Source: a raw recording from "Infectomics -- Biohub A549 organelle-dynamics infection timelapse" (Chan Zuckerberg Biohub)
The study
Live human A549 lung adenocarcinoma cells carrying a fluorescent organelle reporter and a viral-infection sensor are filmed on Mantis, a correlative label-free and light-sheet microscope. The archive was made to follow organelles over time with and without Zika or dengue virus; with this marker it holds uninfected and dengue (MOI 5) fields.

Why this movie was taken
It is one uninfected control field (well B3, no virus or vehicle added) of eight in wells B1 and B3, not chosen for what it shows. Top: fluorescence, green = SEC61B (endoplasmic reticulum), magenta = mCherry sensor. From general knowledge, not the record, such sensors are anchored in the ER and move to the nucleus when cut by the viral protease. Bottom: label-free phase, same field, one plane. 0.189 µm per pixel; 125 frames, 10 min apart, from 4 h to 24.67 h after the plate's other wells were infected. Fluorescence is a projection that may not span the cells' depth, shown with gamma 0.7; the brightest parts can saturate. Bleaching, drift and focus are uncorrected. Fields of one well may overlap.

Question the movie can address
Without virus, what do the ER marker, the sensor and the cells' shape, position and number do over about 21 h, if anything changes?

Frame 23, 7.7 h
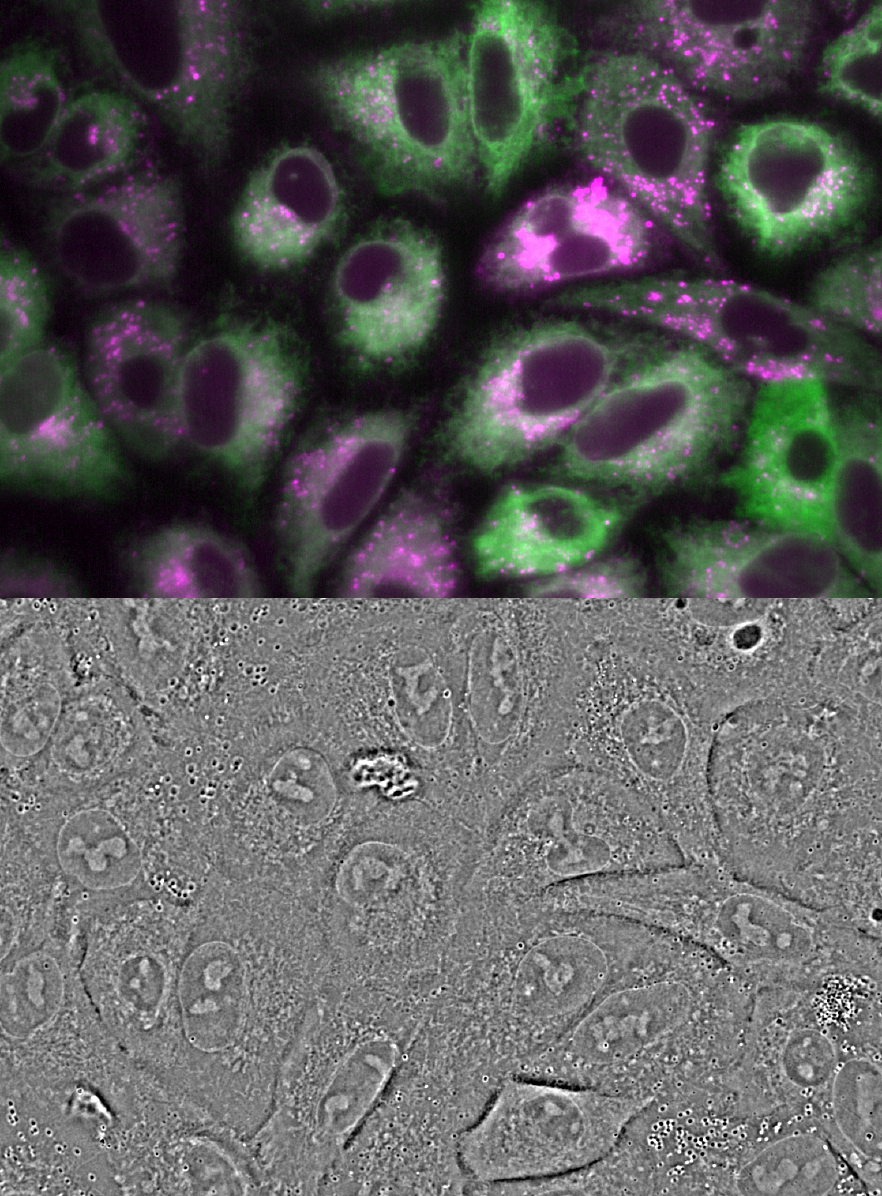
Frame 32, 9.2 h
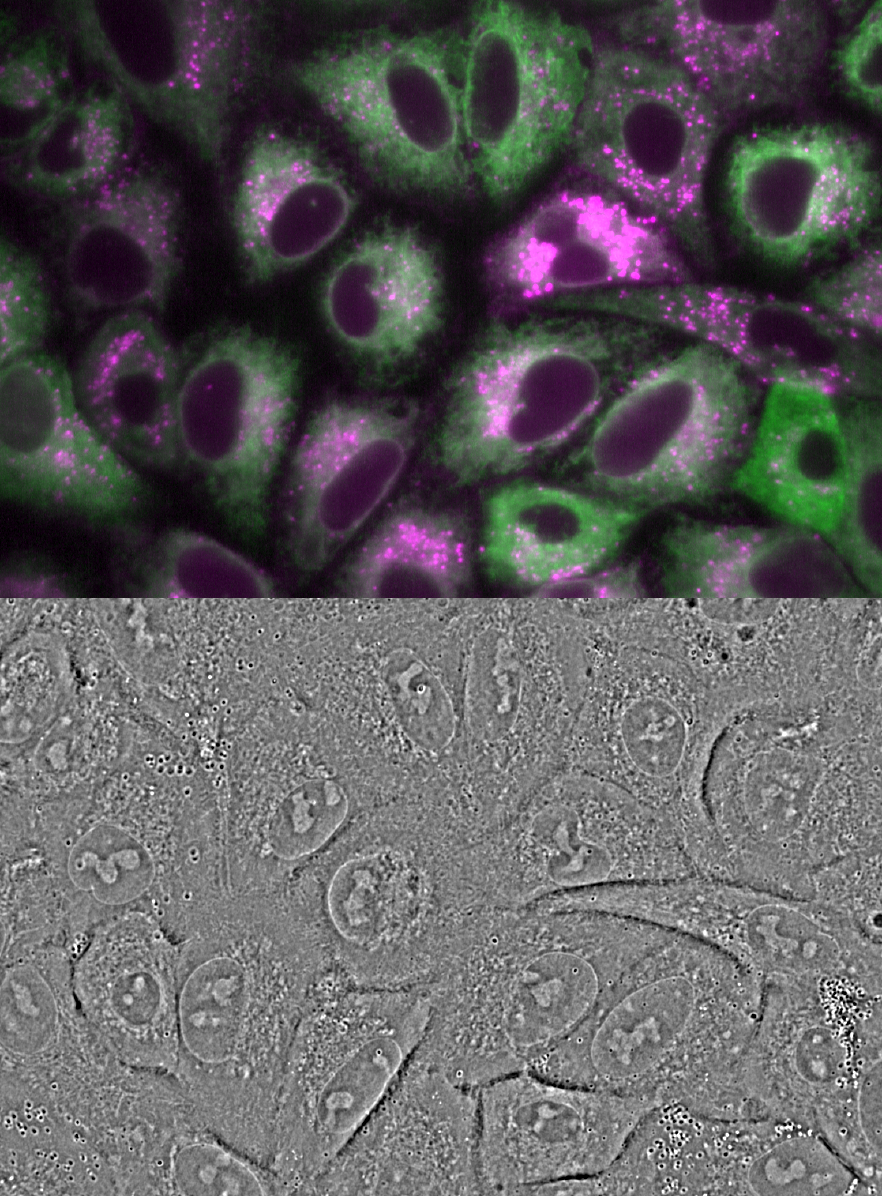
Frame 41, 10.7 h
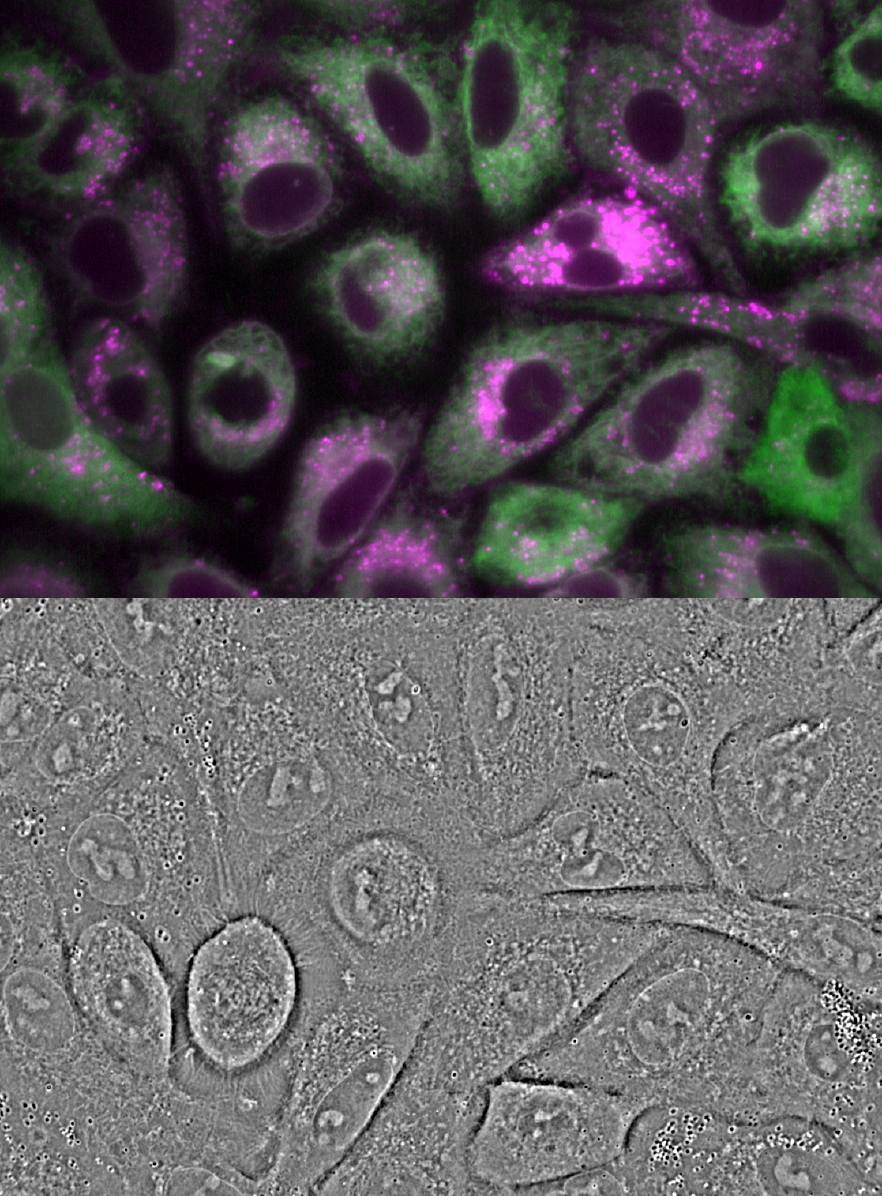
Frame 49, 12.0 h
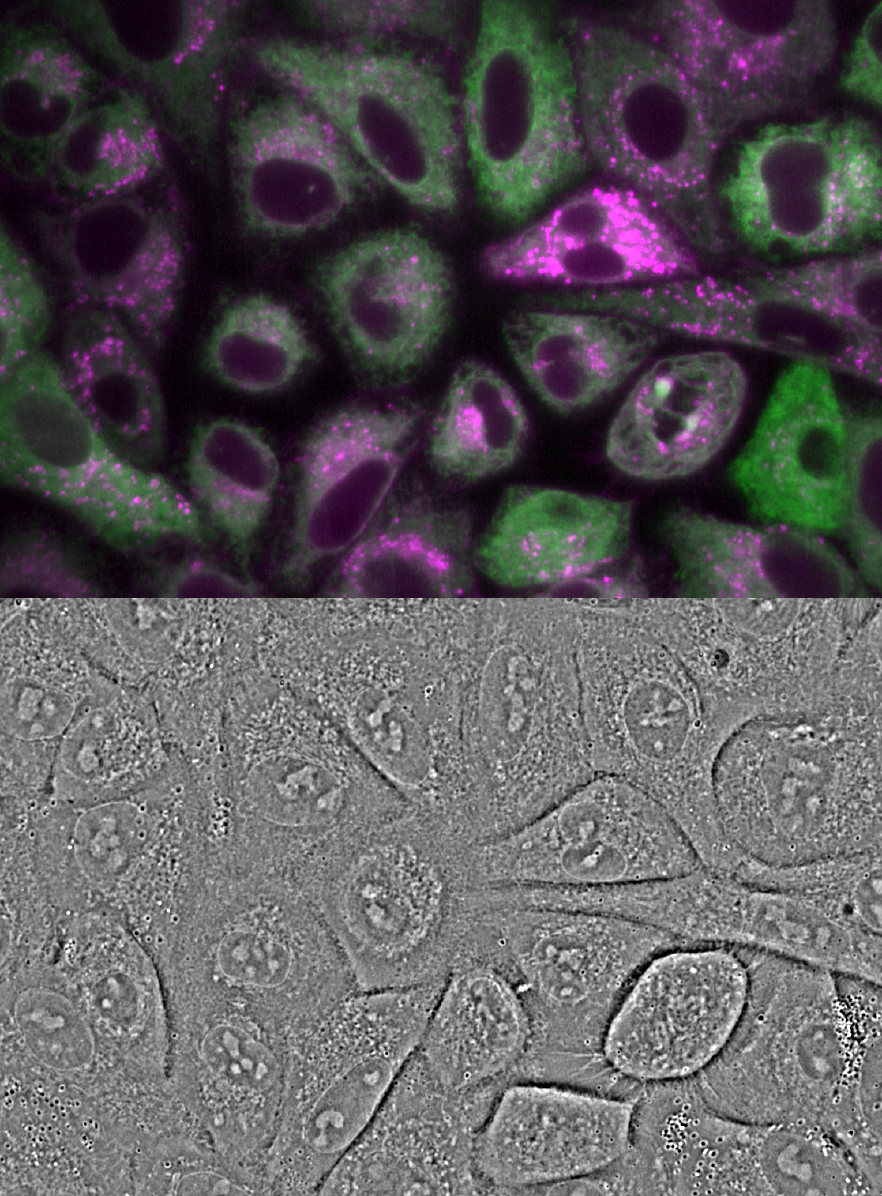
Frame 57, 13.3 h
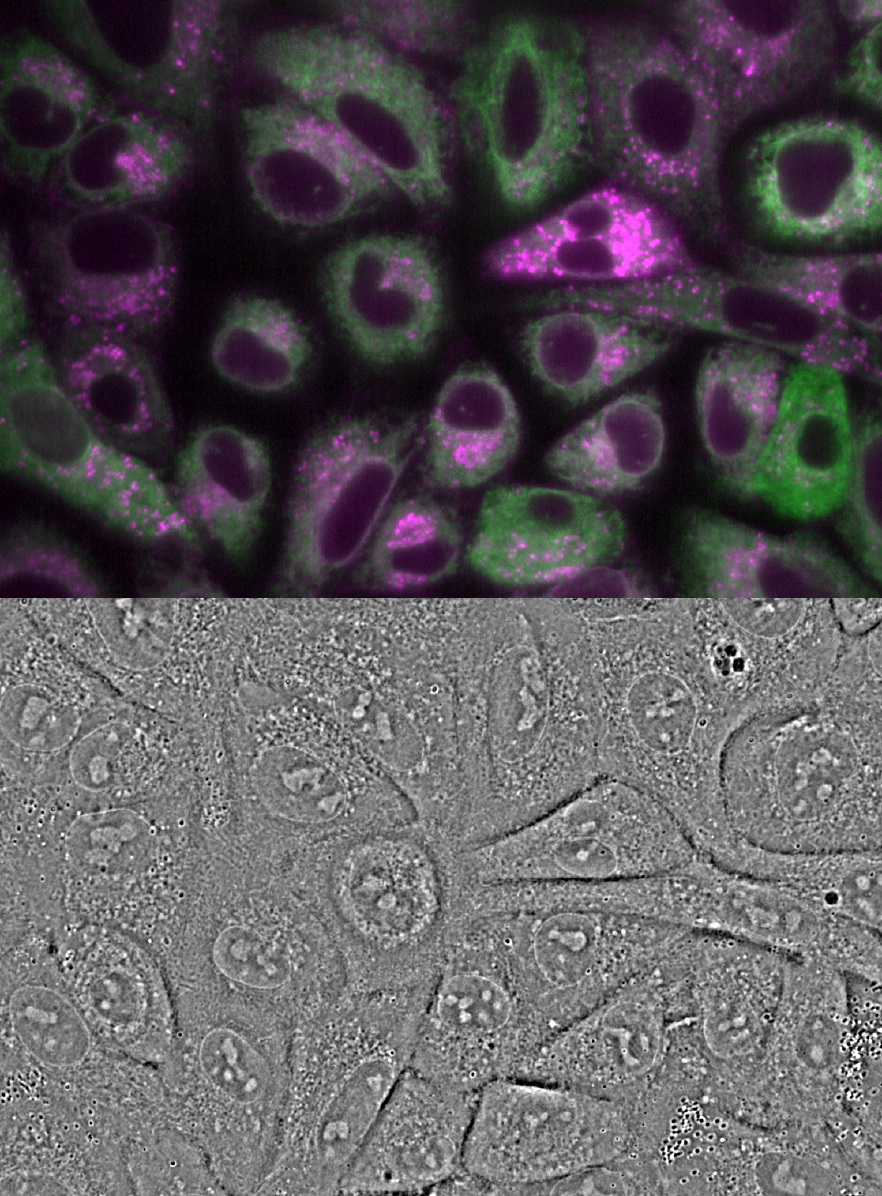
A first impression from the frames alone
Compact SEC61B patches, also enriched in sensor, form beside the spindle zone in some mitoses but not in the brightest expressor. Seen: at 10.7, 11.0 and 12.0–12.2 h each dividing cell holds one or two compact, very bright SEC61B patches bordering the ER-free zone. In the right neighbour two patches lie on roughly opposite sides of it. The patches are gone from the daughters. The upper-right cell has much more SEC61B, yet at 15.8–16.3 h it shows curved sheets and loops with no comparable compact patch. Inference: expression level alone does not predict the patches, which weakens the simple overexpression reading. Cell-cycle-gated ER stacking, a clonal trait of these three neighbours, or pole-associated ER are all possible. Stacked ER from overexpressed membrane proteins is known from other work, but its reversible restriction to mitosis here is not explained.

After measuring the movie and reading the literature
Brief bright ER clumps in some dividing cells
In 5 of 22 dividing human lung cells examined in three uninfected fields of one culture well, the endoplasmic reticulum marker gathered into one or two compact bright clumps near the spindle for two to four frames taken 10 minutes apart, then dispersed; why it happens is untested.

The decisive tests are missing: no spindle-pole marker, untagged ER marker, z-stack or electron microscopy is available, and sensor-free cells gave no patch in 4 mitoses but in poor focus. What follows is therefore mainly description.

As these A549 cells divide, the ER is cleared from the spindle zone and forms curved sheets around it. In 5 of 22 measured mitoses in three uninfected fields of one well, one or two compact SEC61B-rich clumps also appear beside or near that zone for two to four frames. They include the first reader's three cells. In those three the clump is about 3 to 6 times brighter than surrounding ER (2.7 to 4.4 times the cell median), and the sensor is raised about 3 to 5 times, far beyond crosstalk. No phase object is seen there. Four of the five cells were measured cleanly before mitosis and had no clump; M1 could be judged only by eye. Clumps are absent from daughters except for a dot in one daughter for one frame.

The bright upper-right cell indeed lacks a patch. After rough bleach correction, the two brightest dividing cells (one saturated) lack patches and the five positives are intermediate, though one intermediate cell lacks one. On raw brightness, positives are all medium or high (5 of 5, against 4 of 17 negatives), but that threshold was chosen afterwards, correlations are non-significant, and counting three ambiguous bright spots in dim cells as patches removes the effect. All positives precede 13 h, confounding level, time and bleaching. So the reader's narrow inference, that level alone does not predict patches, is supported; a contribution from overexpression is not excluded. The causes the reader listed remain untested.

Replication is narrow: 0 of 5 in the third B3 field, and 0 of 5 compact patches in a dengue field, where weaker bright zones suggest a continuum.

I favour transient crowding of ER sheets in mitosis (about 45%, inferred). A fold or edge-on mass flattened by the projection could look similar (about 20%), since projection type and depth are unknown. Pole-associated ER is equally likely (about 20%): by hand-read angles most patches are on the polar side, but one is near the equator. Bright retracting tips in three other cells, one without sensor, show that some bright ER spots are peripheral.

The nearest paper opened, PMC13337110, shows ER-shaping proteins moving to centrosomes in prometaphase. Tagged Sec61 is also known to stack ER (PMC2737311), and ER-enclosed aggregates clear in mitosis (PMC12143881). What remains new is modest: compact clumps in a minority of mitoses. The record does not mention them, and my search covered only open papers, three of them opened in passages.

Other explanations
(1) Projection effect, about 20%: a folded or edge-on ER mass in a thickened, rounding cell. The projection type and depth are unknown, and such a fold could look compact in both channels. A patch lasting 2-4 frames at 2-5 times the surrounding ER, next to ordinary ER in the same cell, is against simple thickness but does not exclude a fold. (2) Pole-associated ER, about 20%: hand-read centroids (not a computed test) put 6 of 7 patches within about 45 degrees of the later division axis, where chance gives a mean of 45; one M3 patch lies near 80 degrees. No pole marker. (3) Trailing ER from retracting cell edges, about 7%: bright tips are seen at cell rounding in m5 (frame 37), M6 (frame 67) and sensor-free b5 (frame 8), so some bright ER spots are peripheral and need no sensor. (4) Lineage or neighbourhood trait, about 4%: weakened by two positives in another field, whose relation to the first three is unknown. (5) Aggregate, lysosome or autophagic body, about 4%: no phase object and rapid loss speak against it, but no marker tests it. Focus and display scaling alone do not make patches confined to one cell.

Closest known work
Nearest opened: PMC13337110 (passages), HeLa: at mitotic entry tubular ER proteins RTN4, RTN3, REEP5 gather at centrosomes while sheet proteins move away. Same: mitosis-gated local ER redistribution by the spindle. Differs: pericentrosomal enrichment of other proteins; the passages I read give no SEC61B data or compact clumps. PMC2737311 (passages): organised smooth ER induced by tagged cytochrome b5, Sec61 and calnexin, also noted without overexpression. Same: stacked ER of tagged membrane proteins. Differs: the passages describe no reversible mitotic form. PMC12143881 (passages): ER-enclosed protein aggregates, also in A549, are cleared through mitosis. Differs: they pre-exist in interphase nuclei. Not opened, abstract only: PMC6713755, ER at spindle poles in fly spermatocytes; PMC5021524, ER shifts to sheets in mitosis. Left as new: only the occurrence of compact SEC61B plus sensor clumps in a minority (5 of 22) of mitoses.

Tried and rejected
Whole-movie blob detection returned hundreds to thousands of hits from cell edges, perinuclear ER, debris and neighbours, so it gives no interphase rate. Fixed-circle values for M0, m5, m6, M1-before and most after-mitosis values in a check are contaminated by neighbours; M0, m5 and m6 values nevertheless entered the correlations. Four mitoses are edge-cut. Correlations of peak ratio with raw level, bleach-corrected level (rough, from each field's 75th percentile) and frame (rho -0.24, p=0.29) were all non-significant. Field-overlap test by cross-correlation was inconclusive (phase at most 0.16); fields look different by eye. My first draft said that m1, brighter than M5, refutes the reader's contrast; this holds only for raw brightness (0.47-0.49 against 0.30-0.34). After bleach correction M5 is brighter (0.64 against 0.50), so I withdraw that statement.

